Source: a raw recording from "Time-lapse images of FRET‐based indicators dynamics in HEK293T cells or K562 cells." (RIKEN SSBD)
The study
FRET indicators for binding between cells by clustered protocadherins, adhesion proteins involved in neuronal self-recognition, are tested by acceptor photobleaching. Original and optimized linkers, and matched and mismatched protocadherin pairs, are compared.

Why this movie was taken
It is one of several repeats for the matched pair with original linkers. Two live HEK293T populations were mixed and imaged 24 h later: one expresses mouse γB2 with the donor mTurquoise2 in EC1, the other γB2 with the acceptor Venus in EC5, both lacking the intracellular domain. One donor-acceptor contact is filmed, confocal, 60x, one plane. Both panels show the same 27.6 x 7.2 µm field: top, cyan, donor (405 nm excitation); bottom, yellow, acceptor excited directly at 515 nm, not a FRET channel. 60 frames, about 1.05 s apart, 0 to 61.7 s. Between frames 10 (9.4 s) and 11 (10.5 s), a 515 nm pulse was aimed at a 2.8 µm circle (not drawn), about 27% from left and 37% from top of each panel. Donor brightening there would indicate FRET. Lightly smoothed, enlarged 3x (0.046 µm per pixel), fixed contrast per channel, no drift or fading correction.

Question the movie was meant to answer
Does donor or acceptor signal change in the targeted circle after the pulse, and how do both compare with the rest of the contact over time?

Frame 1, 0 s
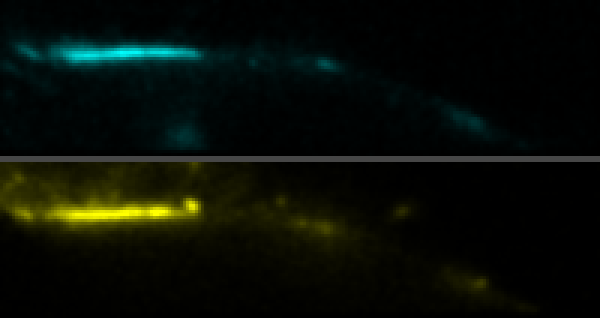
Two HEK293T cells are holding on to each other through clustered protocadherin γB2, which has gathered where their membranes meet. In structural studies, matched protocadherins bind head to tail across the gap through EC1-EC4, while EC5-EC6 contribute to side-by-side pairing in the same membrane, and together these build a zipper-like lattice. Donor in EC1 of one molecule should therefore lie near Venus in EC5 of its partner. Deleting the intracellular domain is known to favour surface delivery of many protocadherins.

Before the pulse, mTurquoise2 and Venus are both concentrated along the same straight stretch of contact, about 7 µm long, with weaker matching patches farther along the border. This fits trans binding that traps γB2 from both cells. Faint Venus haze on one side and a dim mTurquoise2 patch on the other suggest which cell is which, and probably represent protein in internal membranes or out-of-focus surface. A compact Venus spot at the end of the contact has no clear donor partner, so it may be a vesicle or membrane fold in the acceptor cell.

Overlap shows shared location, not nanometre proximity. The pulse, aimed near that end of the contact, will destroy Venus; if Venus was quenching mTurquoise2 by FRET, the donor should brighten there.

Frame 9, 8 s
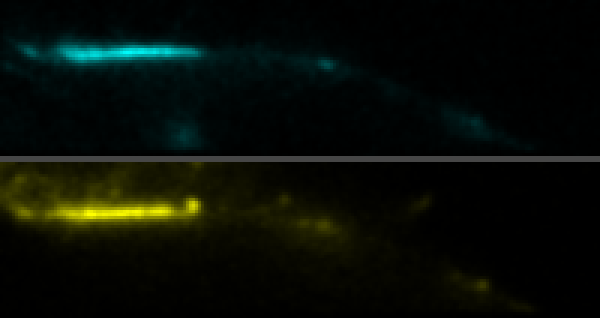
The γB2 contact holds its shape before the pulse, but its fluorescence is not perfectly flat. mTurquoise2 and Venus each keep their extent along the main stretch, which is what a trapped adhesion assembly should look like, although this cannot tell fixed molecules from ones that exchange in balance. Venus dims by 5-8% in 8 s, probably bleached slowly by imaging. mTurquoise2 flickers by about 2%, with a slow drift of a few per cent: slightly up in the part to be targeted, slightly down in its neighbour. Any donor rise after the pulse must therefore be sudden and larger than this drift.

Away from the contact, on the Venus side, a small Venus-bearing body with no visible donor partner creeps away from the border, covering roughly 0.9 µm in 8 s while stretching into a thin, dimmer streak. It is probably a tubular membrane carrier in the acceptor cell, though a surface fold or protrusion leaving the focal plane could look similar. At about 0.1 µm/s it is slower than typical sustained microtubule transport. The compact Venus spot at the contact's end stays put, which favours a membrane fold or a tethered vesicle over a freely travelling one.

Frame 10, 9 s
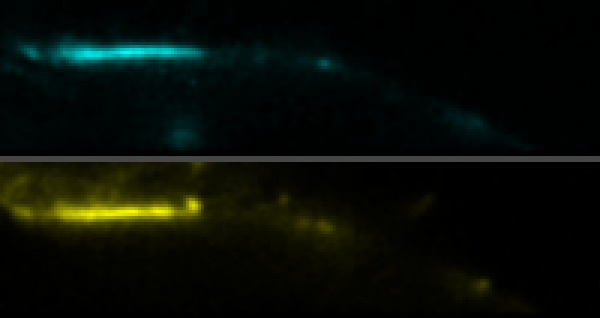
The γB2 contact has not measurably changed in the last image before the pulse. mTurquoise2 and Venus stay concentrated along the main stretch, and their small brightness differences are no larger than the earlier flicker. The thin Venus streak in the acceptor cell is still dim and has barely moved.

The two proteins do not share quite the same extent. Toward the compact Venus spot, mTurquoise2 continues about 1 µm beyond the strong, continuous Venus band, where Venus is weaker. The donor there may have fewer acceptors within FRET range and so could brighten less after bleaching, although brightness in separate channels cannot give a molecular ratio.

The pulse should cover roughly the last 3 µm of the contact, with the compact spot near its edge. The rest of the same contact is the natural control: FRET predicts a donor rise in the target but not there, alongside local Venus loss.

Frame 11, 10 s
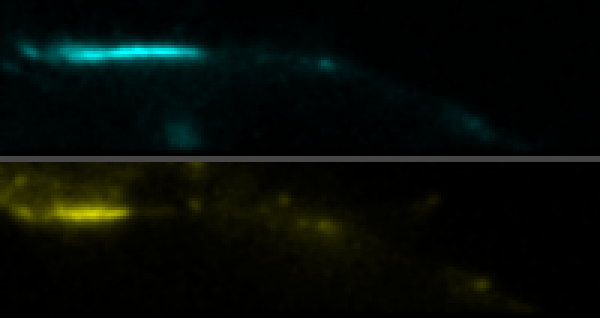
The pulse has destroyed most of the Venus in the targeted part of the contact without pulling γB2 apart, and the donor there brightens at once. Venus drops to about a tenth along about 3 µm, while mTurquoise2 still marks the whole stretch, so the adhesion remains. The acceptor cell's haze beside the target falls to about half. The compact Venus spot falls to a fifth but stays in place, as expected at the circle's edge.

mTurquoise2 jumps by about 13% in the target between the two frames, well above its 2% flicker, while the neighbouring stretch, where most Venus survives, does not change. The donor-rich end beyond the strong Venus band brightens at least as much as the rest. A local step in donor where acceptor is lost is what FRET predicts when quenching is relieved, and would mean an apparent efficiency near 11%. One caution is that yellow-range light alone can brighten related cyan proteins by 10-15% (PMC3072413), so a gain of this size is strong evidence of a response to the pulse but not, alone, proof of FRET.

The surviving Venus is about 14% dimmer than just before, more so near the bleached segment, perhaps from stray pulse light. About a second later, little unbleached γB2 has moved in, which fits trapped protein but is too early to rule out slow exchange.

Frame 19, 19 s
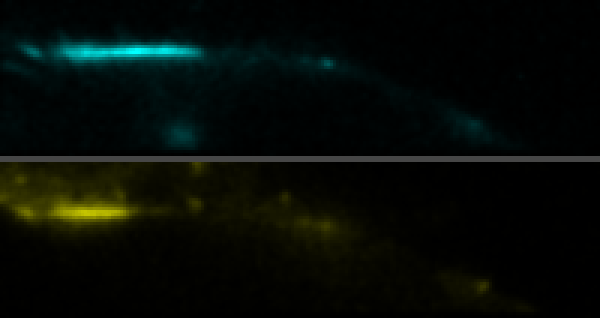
ΓB2 in the acceptor cell is exchanging only slowly along the contact. Nine seconds after the pulse, the bleached stretch holds a faint Venus line at about 12% of its starting level, up slightly from 9%, and its border with surviving Venus is as steep as just after the pulse. Freely diffusing membrane proteins, at a typical 0.1-0.5 µm²/s, would have spread 1-3 µm by now, so most of this γB2 is probably held in the trans-bound lattice. With the intracellular domain deleted, the extracellular contacts are the likelier anchor.

mTurquoise2 in the target stays about 13% above its earlier level, while the neighbouring stretch is level or slightly dimmer. This is a lasting step, several times the flicker, as relieved quenching predicts while Venus stays dark.

The acceptor cell's haze beside the target behaves differently: it climbs from about 47% to 56% of its starting level, faster than the contact line. Some of that protein is therefore mobile, probably in internal membranes or on surface not bound to the partner.

Far from the pulse, the Venus streak moves on, shrinks to a dot and disappears by about 18 s, probably leaving the focal plane.

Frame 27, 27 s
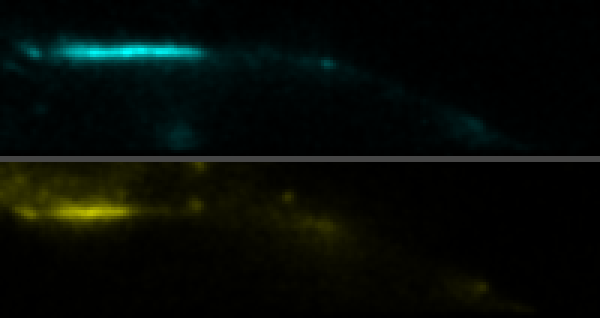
Acceptor-cell γB2 remains largely held in place. Seventeen seconds after the pulse, the bleached stretch still holds only a faint Venus line, and the middle of its border with surviving Venus has not advanced. The border has softened slightly, by about a tenth of a micrometre, which if it were all diffusion would mean roughly 0.004 µm²/s, far below a free membrane protein. That strengthens the case for a trans-bound lattice with slow exchange.

mTurquoise2 in the target stays about 13% above its earlier level while the neighbouring segment is about 4% below. The donor gain at the pulse has therefore not fallen back, as expected while Venus stays dark. Surviving Venus has meanwhile dropped to about three quarters of its starting level, probably mostly through imaging light, so slow Venus changes need the unbleached segment as reference. The haze gap has risen to about 60%.

In the donor cell, a small mTurquoise2 spot appears about 20 s, shifts roughly 1 µm within two seconds, then stays near its new site, fainter. If it is one object, about 0.5 µm/s suits a vesicle on microtubules. The larger donor patch also dims from about 20 s, perhaps by leaving focus.

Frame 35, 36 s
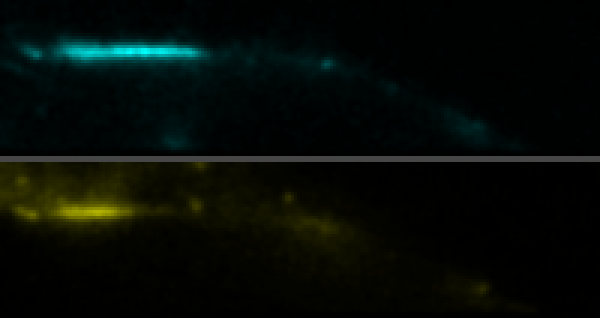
Acceptor-cell γB2 is still mostly held in place 26 s after the pulse. The bleached stretch shows only a faint Venus line, the middle of its edge against surviving Venus has not moved, and the adhesion marked by mTurquoise2 keeps its extent. Exchange with unbleached γB2 along the contact, or delivery from inside the cell, must therefore be slow on this timescale.

The Venus haze beside the target has stopped refilling at about 60% of its starting level, while the haze next to it stays above 90%. Its early, partial recovery suggests two pools: a quick one, perhaps in internal membranes or free surface, and a slow one, perhaps in tilted contact out of focus.

mTurquoise2 shows no new step. Its brightest point wanders, but averaged over each segment the target stays about 12% above its earlier level and the neighbour about 4% below, so the step made at the pulse persists.

The small donor-cell spot remains at nearly the same site, brightest around 30 s, consistent with a tethered vesicle near the focal limit. The larger donor patch becomes smaller, probably by shifting within or out of the plane.

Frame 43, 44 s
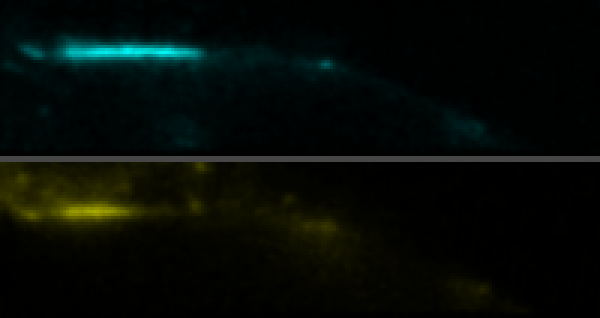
The γB2 adhesion stays mostly held: 34 s after the pulse, acceptor-cell protein has still not visibly refilled the bleached stretch, where only the faint Venus line remains beside an edge whose middle has not advanced. The edge is only about 0.15 µm wider than just after the pulse, which corresponds to an effective spread near 0.003 µm²/s, if all of it is diffusion. The darker gap in the Venus haze also persists near 60%, so part of that pool is slow too.

mTurquoise2 in the target remains about 13% above its earlier level, with the neighbouring segment about 4% below. The gain made at the pulse has neither grown clearly nor reversed in 34 s, as expected if lost Venus is not replaced.

Inside the donor cell, the small spot brightens at nearly its former site from about 41 s, which supports a tethered vesicle moving in and out of focus. The larger donor patch becomes fainter and more diffuse by 44 s, probably leaving the plane. A Venus dot near the weaker distant contact gradually dims, in step with Venus elsewhere on the border, so imaging bleaching is enough to explain it.

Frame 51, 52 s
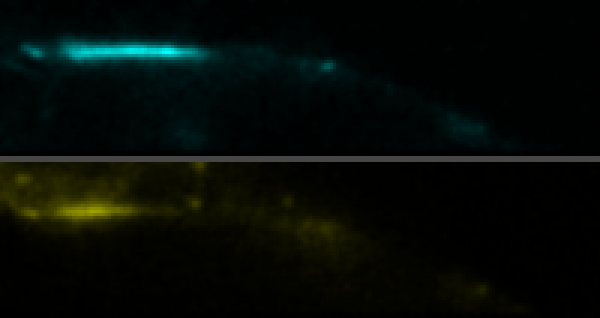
Acceptor-cell γB2 is still mostly held in the adhesion 42 s after the pulse, but slow exchange is now measurable. The middle of the Venus edge has not advanced, yet the edge has widened from about 0.5 to 0.8 µm. The faint line in the bleached stretch keeps its brightness while surviving Venus dims, so as a share of the surviving band it has risen from about 10% to 18%. The line is therefore probably Venus that escaped bleaching plus a small inflow, part early and part slow, largest near the edge. A mostly bound pool with a few mobile molecules would look like this. Venus bleaching tests only the acceptor cell's protein, not the donor cell's.

mTurquoise2 keeps its extent. Its brightest point moves about, but the target as a whole stays 13-15% above its earlier level and the neighbour about 4% below, so the step made at the pulse has lasted.

In the acceptor cell, a small Venus spot appears in the haze near the contact at 49 s, blurs by 51 s and is gone at 52 s, perhaps a vesicle crossing the plane. The donor-cell spot flickers without leaving its site, then nearly vanishes, as expected of a tethered vesicle at the focal limit.

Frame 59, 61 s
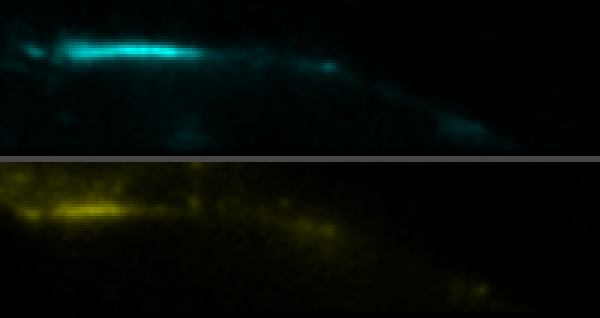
The γB2 adhesion ends the movie still mostly held. 51 s after the pulse, the acceptor cell has not refilled the bleached stretch: a faint line remains, now about a fifth of the surviving Venus beside it, and the edge has softened into a taper without its middle advancing. The haze gap stays at about 60%. Most acceptor-cell γB2 is therefore probably held by trans and side-by-side contacts, since this construct has no intracellular domain to anchor it, while a small fraction exchanges.

mTurquoise2 keeps its full extent. The target is about 17% brighter than before the pulse and the adjoining segment about 4% dimmer. Across the movie, Venus loss is large, local and lasting, and so is the donor gain, though smaller: it began in the first frame after the pulse, stayed within the bleached segment and never fell back. This is the pattern of a modest FRET signal, although a direct effect of the pulse on mTurquoise2 is not controlled here. A modest signal would not mean weak binding: the original linkers may hold the fluorophores too far apart or poorly oriented.

The compact Venus spot is dimmer at the end but stays in place, probably through imaging bleaching or a small focus shift.

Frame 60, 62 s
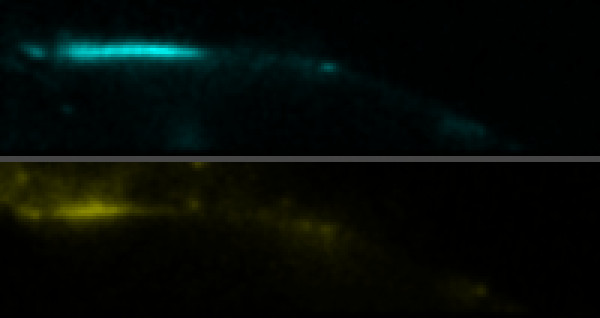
The γB2 adhesion does not visibly change in this last second. Acceptor-cell Venus still tapers off at the same place, with only the faint line in the bleached stretch, and the compact spot at the contact's end holds its place. mTurquoise2 keeps its full extent, and in both frames the target is about 18% brighter than before the pulse while the neighbouring segment is 2-4% dimmer. The gain made at the pulse is thus still present 51 s later.

Inside the donor cell, a small mTurquoise2 spot sharpens from a faint blur, about 0.4 µm closer to the contact. It lies about 1 µm from the site where the earlier spot rested, so it may be the same vesicle, now moved, or another one crossing the focal plane. One such step cannot show directed transport, and nothing is seen to reach the contact. The vesicle's mobility beside the unchanging Venus edge suggests that the cells' interiors remain active while the adhesion's acceptor-side γB2 stays mostly held.

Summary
Two HEK293T cells adhere through protocadherin γB2, which binds its matched partner across the gap and, as known from structural work, assembles into zipper-like lattices (PMC8901172). From 0 to 9.4 s, mTurquoise2 from one cell and Venus from the other mark the same roughly 7 µm contact, with weaker patches farther along the border. By 10.5 s the pulse has removed about 90% of the Venus line from about 3 µm of this contact. mTurquoise2 there brightens at once, and its continuity shows that the adhesion survives.

Unbleached acceptor-cell γB2 returns only slowly. By 61.7 s the middle of the Venus edge has not advanced, but the edge has widened from about 0.5 to 0.8 µm, and the faint line has grown from about 10% to 20% of the surviving Venus. Most γB2 is therefore held, with a small or slow mobile fraction; if the widening is all diffusion, it is only 0.003-0.004 µm²/s. The acceptor cell's haze refills faster, from about 47% to 60% within 15 s, then stops. Meanwhile, small membrane bodies in both cells appear, move and fade, probably vesicles crossing the focal plane.

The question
Answered for both signals. Between 9.4 and 10.5 s Venus in the target falls to about a tenth and stays low to 61.7 s. Venus elsewhere in the main contact drops about 14% at the pulse, then fades to about 60% of its starting level, probably mainly from imaging light.

mTurquoise2 in the target steps up by about 13% in the same second, against 2% flicker. It stays 12-17% up to the end, while the neighbouring segment does not brighten and ends about 4% dimmer. Along the contact, donor gain follows Venus loss. This is what FRET predicts, with an apparent efficiency near 11%. Three other recordings of this pair with original linkers gain 16-22% in the target, and two with optimized linkers gain about 50%, so the signal repeats and depends on the linker. FRET is the best explanation, but yellow-range light alone can brighten related cyan proteins by 10-15% (PMC3072413). A donor-only or mismatched contact given the same pulse is needed to fix how much of this small gain is FRET.

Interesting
1. Acceptor-cell γB2 exchanges little in 51 s despite lacking its intracellular domain, so extracellular trans and side-by-side contacts may suffice to hold it. This would differ from E-cadherin, whose specific immobilisation at junctions needs its tail, with a sizeable part of the trapping non-adhesive (PMC4728362). Confidence is high for slow refilling and moderate for the cause. Test with longer FRAP on γB2 with mutated trans or cis interfaces, and on non-contact membrane.

2. The compact Venus spot at the contact's end has no clear donor partner and persists, dimmed, from 0 to 62 s. It could be a membrane fold, a tethered vesicle, or internalised γB2. Confidence is high that it stays put, low on its identity. Test with z-stacks, a membrane dye and endosome markers.

3. The border changes shape slightly: by the end the unbleached part of the main contact has shifted about 0.15 µm toward the acceptor cell, while the distant weak contact has shifted about 0.26 µm the other way. Uniform stage drift cannot explain opposite shifts, so the cells may be pulling unevenly, although rotation or focus tilt could. Confidence is low to moderate. Test with fixed beads, an F-actin label and myosin inhibition.

